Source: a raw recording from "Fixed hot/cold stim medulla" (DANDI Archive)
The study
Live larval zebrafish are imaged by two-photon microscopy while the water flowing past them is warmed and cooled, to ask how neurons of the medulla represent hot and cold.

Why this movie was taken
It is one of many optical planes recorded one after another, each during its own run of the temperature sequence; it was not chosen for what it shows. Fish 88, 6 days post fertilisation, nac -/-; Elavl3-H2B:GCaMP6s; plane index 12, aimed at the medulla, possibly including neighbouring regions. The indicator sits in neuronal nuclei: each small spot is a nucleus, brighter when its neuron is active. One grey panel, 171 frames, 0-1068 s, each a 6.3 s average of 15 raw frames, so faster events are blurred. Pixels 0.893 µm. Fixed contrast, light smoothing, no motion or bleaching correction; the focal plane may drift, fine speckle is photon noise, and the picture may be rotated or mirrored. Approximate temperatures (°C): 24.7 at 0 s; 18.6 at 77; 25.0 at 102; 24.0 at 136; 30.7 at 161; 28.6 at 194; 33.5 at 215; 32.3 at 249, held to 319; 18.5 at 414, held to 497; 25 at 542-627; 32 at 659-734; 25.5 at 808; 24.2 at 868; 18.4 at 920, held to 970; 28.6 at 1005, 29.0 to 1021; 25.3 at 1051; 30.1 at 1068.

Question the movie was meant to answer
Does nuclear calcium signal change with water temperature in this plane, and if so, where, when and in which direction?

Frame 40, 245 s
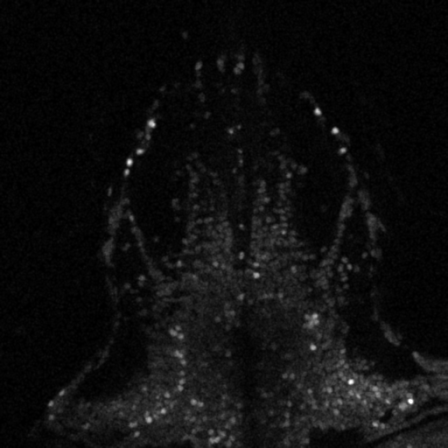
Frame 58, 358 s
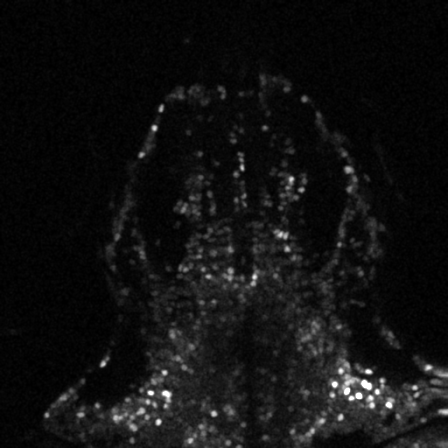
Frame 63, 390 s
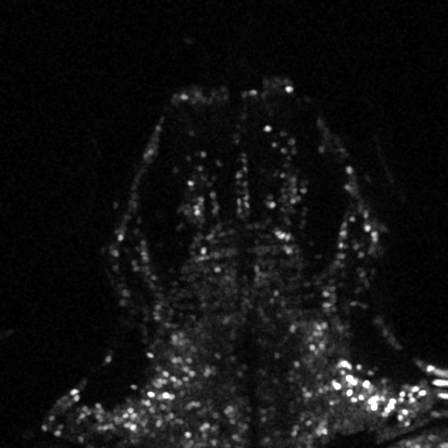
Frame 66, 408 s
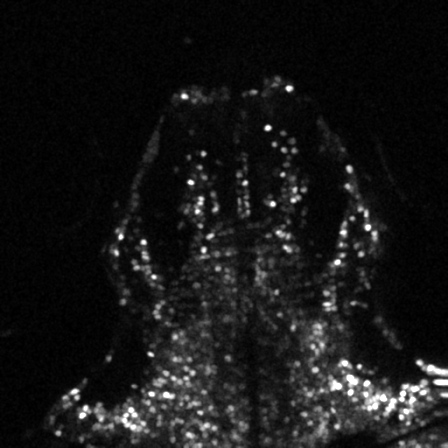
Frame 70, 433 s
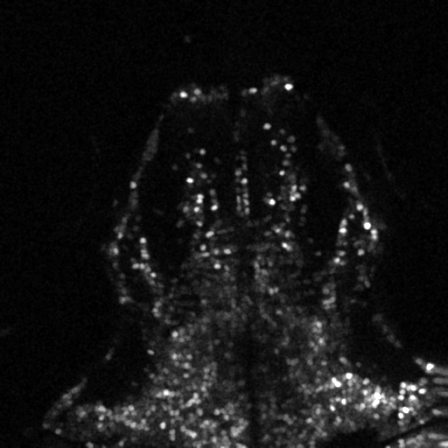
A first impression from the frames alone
The same few nuclei seem to light up in separate fast-warming episodes. Seen: in the close-ups at 214 and 666 s, after separate fast warmings to about 32-33 °C, bright nuclei occupy matching positions. They are a stacked pair just medial to the cold cluster, a nucleus between the pair and the lateral arm, one partway along the arm and one near its outer end. At 1068 s (about 30 °C, rising) the pair and the outer nucleus again appear in place. At 1005 s (about 28.6 °C) two nuclei partway along the arm match, without the pair. The pair is not obvious at 57 or 358 s, during cooling. Inference: a small repeatable warming-linked or warming-evoked motor ensemble, more specific than the diffuse bursts the notes describe. Main alternative: each warming moves the tissue to a similar depth and exposes the same indicator-rich nuclei.

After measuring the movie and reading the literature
Some hindbrain cells light up at repeated warmings
In one plane of a young zebrafish's hindbrain, 12 of 19 cells that lit up during one fast warming lit up again in at least two of four other warmings, and a shift in focus does not explain most of them, although what drives the cells is untested.

Cooling drives most of the bright activity in this hindbrain plane. The question was whether a few nuclei beside the cold cluster return at each fast warming, and whether that is activity or focus. Three decisive checks could not be run: no tail record, no unaveraged frames and no adjacent planes. The cause is therefore untested.

The reported positions do recur. Frames 35, 107 and 171 show the same stacked pair and outer cell, with registered peaks agreeing within about a pixel. But it is not one fixed group. Of 19 right-arm nuclei active at the 627-659 s warming, 12 were active in at least two of four other warmings, 5 in none, and 1 of 103 arm nuclei in all five. The pair is clear in two full warmings and the final frame. Slower or cooler warmings recruited 8 of the 19. Three coolings of 31-34 active cells each shared 0, 1 and 0 of them.

Focus is the serious rival because temperature moves this tissue repeatably. I scored depth from the texture of silent cells. Frames 28-29 resemble frame 106 (0.80-0.82), yet the pair is dark in the former and bright in the latter; frames 162 and 109 behave similarly. In the eight most depth-similar frames without warming, 14 of 19 cells stay below half their peak; five do not. So projection of a moving plane cannot have produced the whole result, but it distorts amplitudes and offsets: the pair vanishes within one frame at 37, too fast for a nuclear indicator. Averaging over 6.3 s hides order and fast bursts but cannot create recurring positions. The recording ends at 1068 s, during the fifth warming, so only its start is seen.

Other recordings support a warming-related class in five of five, with limits: it is strong in three planes of fish 88, but in fish 73 and 62 the response at about 210-240 s is no larger than in a window without change. Depth was not scored there.

What the cells encode is open. The pair is dark at 30.6 °C in one warming and on at 29.6 °C in another. Two onsets coincide with wide bursts, but a large burst at 25 °C leaves it dark, and in the final frame it lights with only a modest burst. 'Motor ensemble' remains unproven.

The record has no results and no paper was found. The nearest paper opened shows heat-excited ventral raphe neurons with the same kind of nuclear indicator, independent of tail movement. What is left as new is modest: recurring lateral cells, and a pair that joins only some warmings.

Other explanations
1. Depth exposure alone: ~0.1 as the whole cause; near certain as a modifier of amplitude and offset. For: repeatable focal excursions with warming, 5 of 19 cells not separated by the matched frames. Against: texture-matched frames with the pair dark, 14 of 19 cells separated.
2. Motor/struggle activity provoked by warming: untested; ~0.4 for the pair. For: pair onsets at frames 34-35 and 104 fall on wide medial bursts (0.078-0.104 of 231 nuclei, median 0.022), while warmings without a clear pair had at most 0.048. Against: burst 0.095 at a steady 25 °C (frame 96) left the pair dark, and frame 171 had the pair with only 0.039.
3. Absolute hot threshold: poor for the pair (dark at 30.6 °C, frame 27; on at 29.6 °C, frame 104) and for the arm nuclei (0.16 near 24-25 °C). Possible for cells in other planes that stay up through the 32 °C hold.
4. Chance overlap: <0.02 (0 of 160 shifts; hypergeometric p 1e-6 to 2e-3).
5. Flow or valve switching, or rate of warming: not excluded; the slower 18-25 °C warming recruited 6 of 19.

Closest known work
PMC5282529 (opened), the nearest: ventral raphe neurons in elavl3:H2B-GCaMP6s larvae are excited by laser heat under two-photon imaging, also in trials without tail movement. Same: nuclear indicator, heat-excited hindbrain neurons. Different: focal infrared heat, raphe, stimulus averages. Left as new: only the recurring identity of lateral medullary cells across flow warmings, and a pair that joins some of them.
PMC5025543 (opened): heat and cold as stressors; behaviour and cortisol only.
PMC13121368 (opened): acoustic whole-brain activity maps; no thermal ensemble in the passages read.
PMC10849091 (not available), known only as cited in PMC13121368: preoptic area and habenula in temperature navigation.
Lead from memory only, not opened: Haesemeyer et al. 2018, heat-evoked swimming circuit (guessed id PMC5985529 not available).

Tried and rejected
A one-dimensional depth index was contaminated by activity and replaced by bright-cell-masked texture similarity; the first embedding failed on a code error. Selection on frame 107 alone is circular, so cells chosen on one warming were tested on the others. A fixed small ensemble was rejected (1 of 103 cells in all five warmings). A sharp 26-28 °C threshold was rejected: slower and cooler warmings recruit 8 of 19. Rapid adaptation was rejected because depth changes during the hold. Saturation is near zero in warming frames, high only in cold, and could hide warming cells during cooling. A burst-only reading of the pair was rejected because of frame 96.

